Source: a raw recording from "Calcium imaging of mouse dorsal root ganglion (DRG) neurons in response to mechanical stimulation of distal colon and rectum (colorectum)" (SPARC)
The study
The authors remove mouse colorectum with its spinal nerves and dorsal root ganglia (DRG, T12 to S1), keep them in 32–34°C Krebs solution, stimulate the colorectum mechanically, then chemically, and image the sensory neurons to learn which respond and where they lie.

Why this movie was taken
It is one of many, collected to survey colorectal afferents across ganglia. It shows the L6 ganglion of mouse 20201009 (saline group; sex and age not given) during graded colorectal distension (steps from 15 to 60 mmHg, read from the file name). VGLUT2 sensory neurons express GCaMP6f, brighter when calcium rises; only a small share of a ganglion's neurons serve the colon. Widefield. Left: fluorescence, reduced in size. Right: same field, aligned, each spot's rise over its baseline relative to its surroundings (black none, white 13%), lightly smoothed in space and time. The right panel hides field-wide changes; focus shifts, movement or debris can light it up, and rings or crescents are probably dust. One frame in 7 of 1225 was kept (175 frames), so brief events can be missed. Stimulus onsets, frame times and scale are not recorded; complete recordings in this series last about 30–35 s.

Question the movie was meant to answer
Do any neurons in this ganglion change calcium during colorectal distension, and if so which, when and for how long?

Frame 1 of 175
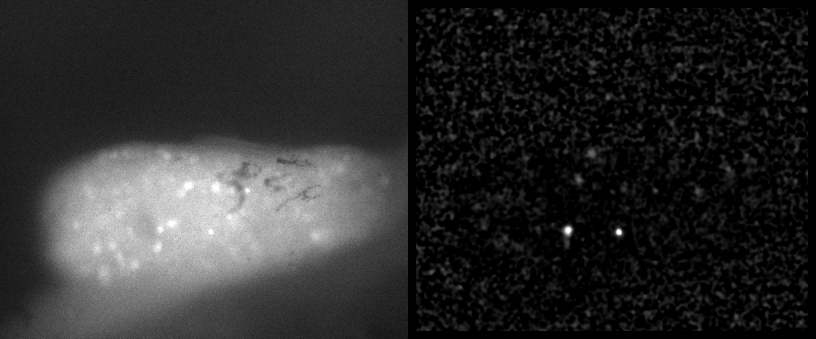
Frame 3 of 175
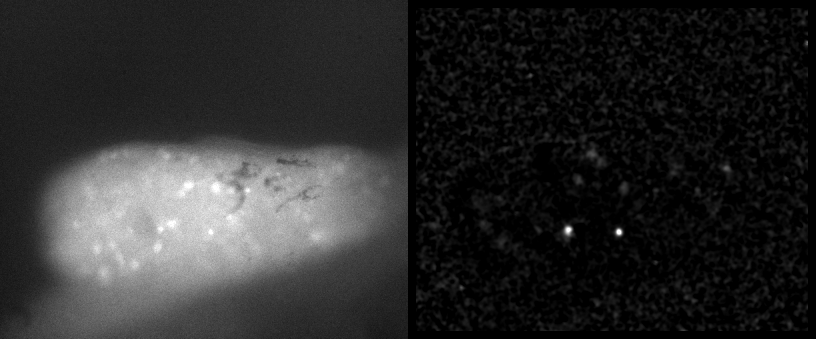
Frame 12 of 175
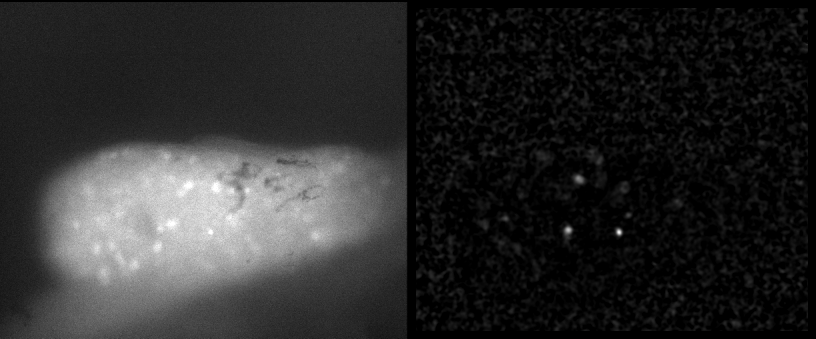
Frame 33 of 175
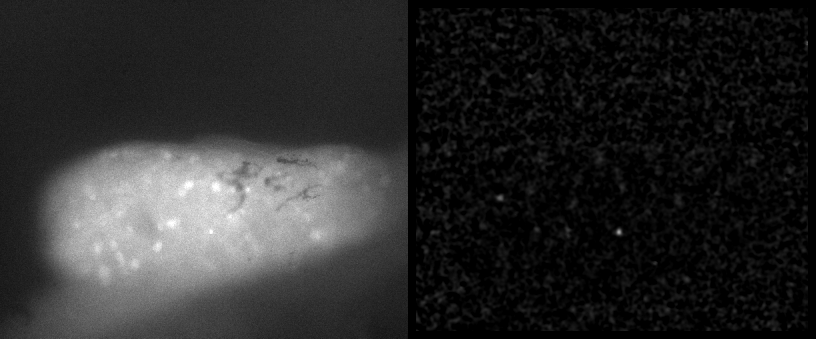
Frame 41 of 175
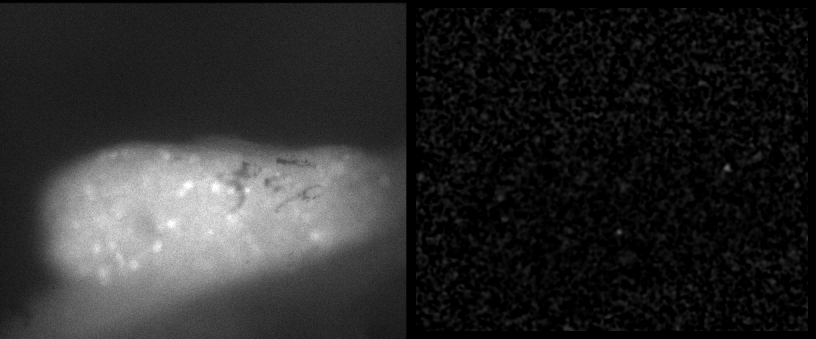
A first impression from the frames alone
One weak site lights briefly during all four ganglion displacements. In the aligned panel the same place brightens at frames 10-12 and 30 (first pull), 59-60 (second), 89-95 (third) and 114-115 (fourth). The notes treated these as separate bursts or a hazy neighbour. It is the only compact site seen to return in every pull. It fades while the ganglion is still held, and it does not grow clearly with pull size, so simple misalignment fits poorly. If pulls mark distension, it could be a deep, rapidly adapting or low-rate afferent, weaker but more repeatable than the three bright cells. Against this, latency varies and the site is also faintly lit at frames 1-5 and 170, so spontaneous bursts that happen to fall in pulls remain possible.

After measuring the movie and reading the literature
A weak nerve cell flickers during every gut stretch
One faint sensory nerve cell gives short calcium flashes in each of four tissue pulls that probably mark gut stretching, but it also flashes when nothing moves, and the timing is not tight enough in one recording to tell a weak stretch sensor from a cell firing on its own.

Against the claim first: the four-pull pattern is seen in one cell in one movie and did not repeat in the one movie that could test it. In the Lyr1 recording of the ganglion the spot gives one clear flash, in the fourth pull, and none of four pull onsets is matched. Focus differs there, so this weakens rather than excludes the idea.

The weak site is nevertheless a real cell. Divided by the tissue around it, a spot the size of other responding cell bodies gives separate flashes of about 2-5% against 0.6% noise, always in the same place and for three region sizes. A still image moved by the measured residual shifts yields at most 0.5%, and flashes rise and fall while the ganglion is held still. They are present in the unprocessed-contrast panel, so display smoothing did not make them; keeping one frame in seven may merge spikes and blur onsets.

The ganglion is pulled four times, at about frames 8-31, 40-64, 73-97 and 105-129, each pull larger. The published protocol has four 5-s steps from 15 to 60 mmHg, so the pulls probably mark these; this is inference. The cell flashes in 4 of 4 pulls, and 3 of 4 begin within a frame of the pull; the third is 11-15 frames late. Of 12 events, 9 start in pulls; the others are at frame 1 and about 163 and 169.

Timing alone cannot decide. Shuffling the flashes gives p 0.013-0.021 for onset locking, 0.10 at a stricter threshold, 0.045-0.098 for events in pulls, and 0.15-0.34 for empty gaps. This site is the best of 37 tested, and a best p of 0.016 among 37 is expected by chance about as often as not. The simpler in-pull average is unspecific: 16 of 45 sites pass. Nor is it the only site active in every pull: x319, y167 is too, though it also fires outside.

A low-threshold distension afferent with sparse, partly ongoing firing remains likeliest (about 45%), with spontaneous firing close behind (about 38%). 'Rapidly adapting' is not supported, because new flashes come late in pulls 1-3.

Little of this would be new. The same laboratory calls neurons responding at all four pressures low-threshold muscular, 34% of L6 colorectal afferents, and reports that near threshold they give only a few spikes over seconds, each above 3% and lasting 1-2 s. What is left is the sparse firing at the largest pull, where the source paper expects above 2 Hz. A full-rate trace, pressure log and repeats in one focal plane would decide.

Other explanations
1. Ongoing (spontaneous) firing that fell in pulls by chance: about 38%. For: events at 1, 163, 169; variable latency; uncorrected p 0.01-0.10, not significant after selection; no repeat in Lyr1. Against: 4 of 4 pulls, 3 onsets within a frame, silence at 131-160.
2. Sensor of active gut-wall contraction, or of pull on nerve or ganglion, rather than luminal pressure: about 12%. For: variable latency; late events could be contractions. Against: no contraction was measured; bowel not seen.
3. Misalignment, focus or dust: about 3%. Against: predicted motion signal at most 0.5%; events rise and decay within a static hold and occur at 163-169 with almost no movement. Focus change was tested only by a whole-field index.
4. Light scattered from a bright neighbour: about 2%. Against: separate compact spot, no shared fast signal.
'Rapidly adapting' is not supported: new events come late in pulls 1, 2 and 3.

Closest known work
Nearest: PMC6513768 (opened): same laboratory, GCaMP6f colorectum-L6 preparation, 791 afferents; 34% of L6 afferents low-threshold muscular; near threshold, colorectal afferents give only a few spikes over seconds, each usually above 3%, back to baseline in 1-2 s. Same: class, event size, sparse firing. Left as new: at most that firing stays sparse up to the largest pull with variable latency, in one cell and not repeated.
PMC7991386 (opened): same class definition; differs in reporting distension firing generally above 2 Hz.
PMC6288476 (passages): muscular afferents respond over a wide range from low threshold; muscular-mucosal afferents also to contraction; rapidly adapting distension responses are described for mesenteric afferents specific to the splanchnic path, not the pelvic path expected for L6.
PMC3791392 (passages): stretch-activated rectal afferent endings with muscle paralysed, so contraction is not required; endings, not somata.

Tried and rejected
First trace was 4-6 px off because panels are 408 px wide; re-centred from event maps. A shared pump or illumination rhythm behind the roughly 6-frame event spacing: rejected, fast correlations with six cells -0.19 to 0.05, with the ganglion mean 0.26. In-versus-out test as proof of locking: rejected, 16 of 45 sites pass. Lyr1 and Lyr2 as one run on two cameras: judged unlikely, since displacement onsets and shared cells' activity differ. Growth with pull size: only the last pull is larger. Raw-data reduction: the site is seen in the left panel, so the right panel's smoothing did not create it; keeping 1 frame in 7 can hide or merge spikes and blur onset times, but cannot make 5-frame rises; brightness division by a local ring could be biased by a changing ring, but three ring sizes agree and the core itself rises.

